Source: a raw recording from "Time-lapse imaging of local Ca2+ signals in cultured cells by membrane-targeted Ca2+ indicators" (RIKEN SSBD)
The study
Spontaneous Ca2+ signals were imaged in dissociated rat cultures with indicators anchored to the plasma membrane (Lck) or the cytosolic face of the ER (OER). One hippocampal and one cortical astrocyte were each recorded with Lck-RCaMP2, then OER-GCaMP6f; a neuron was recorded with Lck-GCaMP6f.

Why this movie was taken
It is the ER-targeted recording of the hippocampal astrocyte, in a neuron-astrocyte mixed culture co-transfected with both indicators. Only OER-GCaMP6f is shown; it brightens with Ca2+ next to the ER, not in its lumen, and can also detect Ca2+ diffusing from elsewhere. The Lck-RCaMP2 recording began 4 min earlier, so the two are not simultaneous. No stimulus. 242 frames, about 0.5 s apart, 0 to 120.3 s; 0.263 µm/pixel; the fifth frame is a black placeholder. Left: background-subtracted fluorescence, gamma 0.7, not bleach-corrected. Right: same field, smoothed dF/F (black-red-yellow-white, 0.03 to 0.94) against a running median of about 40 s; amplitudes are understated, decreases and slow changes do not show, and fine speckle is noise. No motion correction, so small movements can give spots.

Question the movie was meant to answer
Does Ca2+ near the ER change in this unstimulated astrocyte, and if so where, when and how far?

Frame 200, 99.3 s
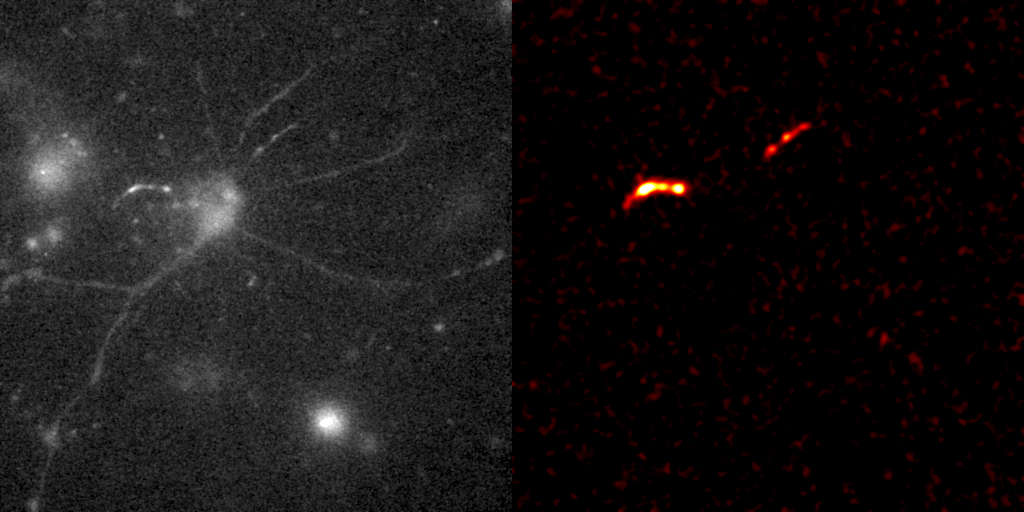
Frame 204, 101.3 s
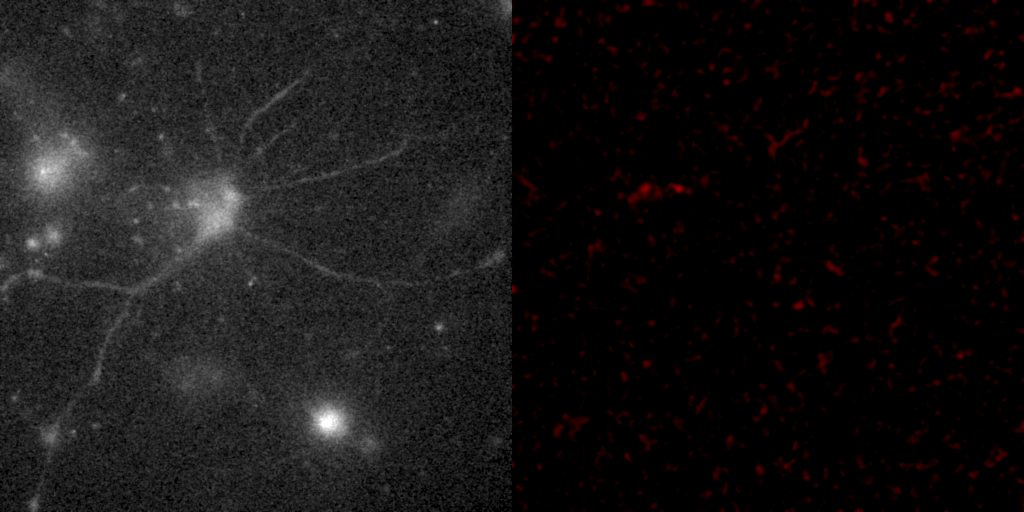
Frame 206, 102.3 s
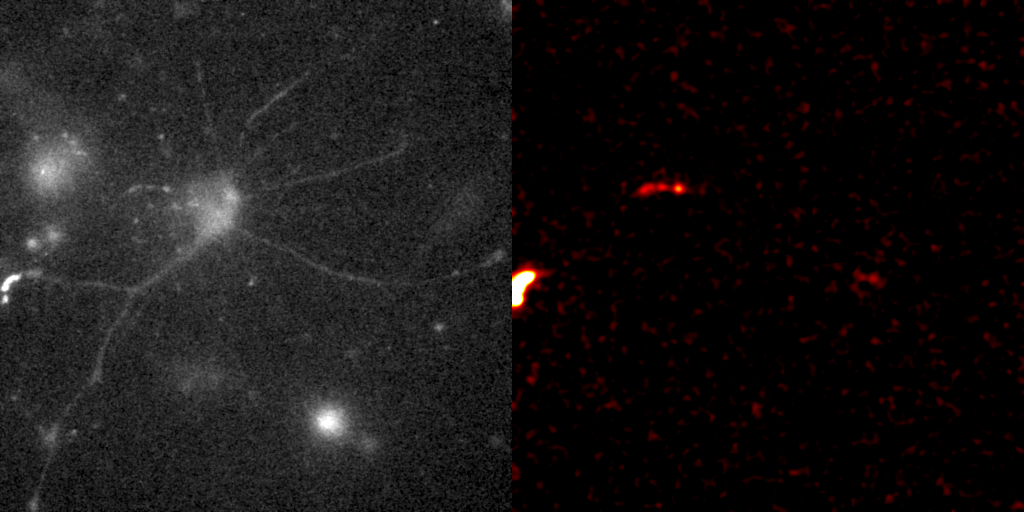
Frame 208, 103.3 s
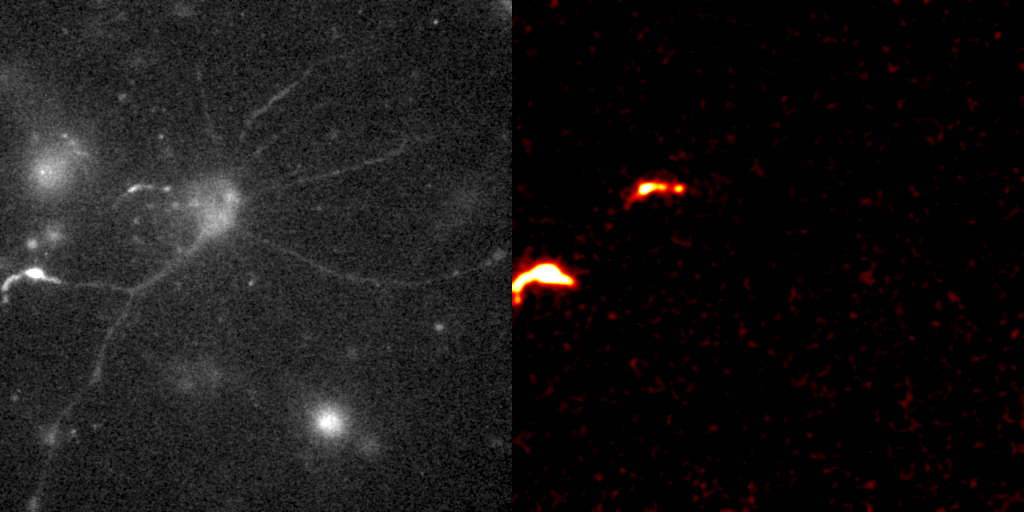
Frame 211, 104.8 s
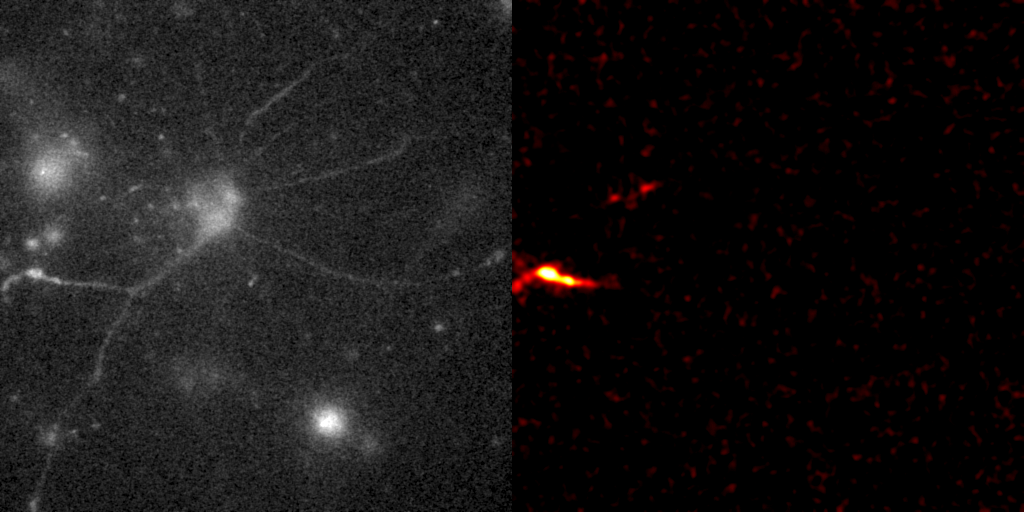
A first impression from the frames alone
One strand fires twice in about 3 s, starting from opposite ends. Seen: the first response (98.8 s) lit the outer part and then added a somaward peak; the second (101.8 s) was strongest first at the somaward bead and then shifted outward, reaching nearly the same brightness. Known: after release, IP3 receptors inactivate and stores need refilling, so a quick full repeat is not expected if the store was emptied. Inference: the first event used only part of the store, or entry through the plasma membrane drove one or both. It is the only clear short-interval repeat in the movie.

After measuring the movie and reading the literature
Astrocyte strand re-fires within seconds, from opposite ends
In one resting cultured astrocyte, one thin strand lit up with calcium twice within about three seconds, once led by its outer part and once by the end nearer the cell body, after which the outer part flared again in a separate step.

The tests that would settle mechanism (a luminal ER sensor, external Ca2+ removal, neuronal block, faster frames) cannot be run on this movie, and the count is one pair of responses in one strand of one cell.

The strand lies beside the soma, is about 16 µm long and is visible at rest with both indicators. At 98.8 s its outer part is at 55% of peak while the bead nearest the soma is at 5%; half a second later everything peaks. The signal falls to 7-13% of peak. The bead then rises at 101.3 s and reaches 65% of its first peak at 101.8 s, with the outer part at 27%. At 102.3 s the bead dims; at 102.8 s the outer and middle parts jump while the bead hardly changes. So the observation is confirmed, but the second response is not a smooth outward shift: the sequence is outer, bead, outer. Drift, clipping, neighbouring spots and field brightness do not explain it, and the unaveraged single-frame maxima show the same order.

One measurement disagrees. A single half-rise lag along the strand shows outer-first in event 1 and no lag in event 2. I infer that the later outer surge dominates that measure; the claim of opposite ends therefore rests on frames 204-206.

The best account is two or more initiation sites in one strand. Supporting it, the outer part fired alone at frame 108 and the bead alone at frame 192. That the bead ignited the outer part is untested: 9 µm in 1-1.5 s is a plausible wave speed, but the isolated bead event at frame 192 ignited nothing. The leading rival is repeated outside drive. Each response begins within a frame of activity on a distant branch, and distant onsets coincide more than a uniform chance model predicts; with a stricter null this weakens to p 0.04 in this movie and 0.06-0.07 in the Lck film, and vanishes at one-frame tolerance.

The first reader's inference, a partly used store or membrane entry, cannot be judged. Nor is the repeat as exceptional as claimed: weaker short repeats occur elsewhere in both films, and the leading end changes in 1 of 7 other event pairs here and 2 of 24 in Lck, at longer intervals.

No paper for the dataset was available. The nearest opened result is PMC7170846, where astrocyte nodes start their own spontaneous events and some spread to neighbours. What is left as new is a change of leading end within about 3 s, seen once.

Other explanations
(1) Repeated outside drive, e.g. transmitter from neurons in the mixed culture. For: event 1 starts in the same frame (199) as an upper-right branch; event 2 within a frame (204-205) of a left-edge process. Field-wide same-frame pairs of distant onsets: main 7 against 2.6 expected, p 0.02; Lck 14 against 5.9, p 0.004. Against: with a stricter null that keeps slow rate changes (onsets jittered by 5-10 frames) p is 0.04 for main and 0.06-0.07 for Lck, and within +-1 frame 0.26-0.43. Weak, post hoc. About 25%; can coexist with the main account.
(2) Two overlapping strands or another cell's neurite. For: beaded form, mixed culture, ends that can fire alone. Against: ridge agrees within about 0.7 px over most of its length, one ridge at rest in both channels. Sub-resolution overlap not excluded. About 10%.
(3) One prolonged event with a flicker. For: outer residual about 5 SD. Against: trough 7-13%, separate bead and outer steps. About 4%.
(4) Motion, focus or illumination. Against: sampled drift at most 0.25 px during the event, neighbours and soma flat, field median unchanged in frames 203-207. Under 1%.
Store fraction versus membrane entry (the first reader's inference): untestable here. Its premise that a quick repeat is unexpected is weak: the outer part had 4 s, and single puffs appear not to affect luminal ER Ca2+ (PMC7253181).

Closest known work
Nearest: PMC7170846 (opened, passages read): astrocyte nodes in slices start local spontaneous events, each node with its own pattern, some spreading along shafts to the next node; the authors say order could be a wave or sequential outside activation; thapsigargin reduces events. Same: separate initiation sites, bead-to-bead spread. Differs: slices, cytosolic GCaMP6s; the passages read do not describe one process led from opposite ends in successive events. Left as new: only the lead change within about 3 s, n = 1.
PMC11089000 (passages read): history-dependent distal-to-soma spread over seconds in vivo; whole-cell scale.
PMC7253181 (passages read): partial ER depletion stops puffs in HEK cells; single puffs appear not to lower ER Ca2+.
PMC5702060 (passages read): puffs arise at fixed, reused sites in HEK cells.
PMC8533159 (review, passages read): microdomain events from TRPA1 entry or mitochondria.
PMC6127726, PMC9971896, PMC7957061, PMC7438061 (passages read): no direct match in those passages.

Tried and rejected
Not possible here: luminal ER Ca2+, external Ca2+ removal, blocking neurons, IP3 uncaging, faster frames, simultaneous Lck signal. Not run: fitted diffusion model.
Went against the reading: half-rise lag of event 2 is 0.00, not reversed; bead-only event at 192 without outer response; weak short repeats and lead changes elsewhere make it less special; field synchrony weakens under a local-jitter null; nothing comparable in this strand in Lck.
Artefact checks, none explains it: drift, clipping, neighbours, field level.
Processing: measurements use the left panel (lightly smoothed 8-bit, gamma undone by me), not the dF/F panel or its running median; no projection or frame averaging enters the traces. Raw per-frame maxima show the same order. Spatial smoothing and boxes can blur sites together, not create a time order; 0.5 s sampling can hide the true order within a frame.
Literature: puff-interval and lead-reversal searches gave no direct match; two last searches were refused for budget.

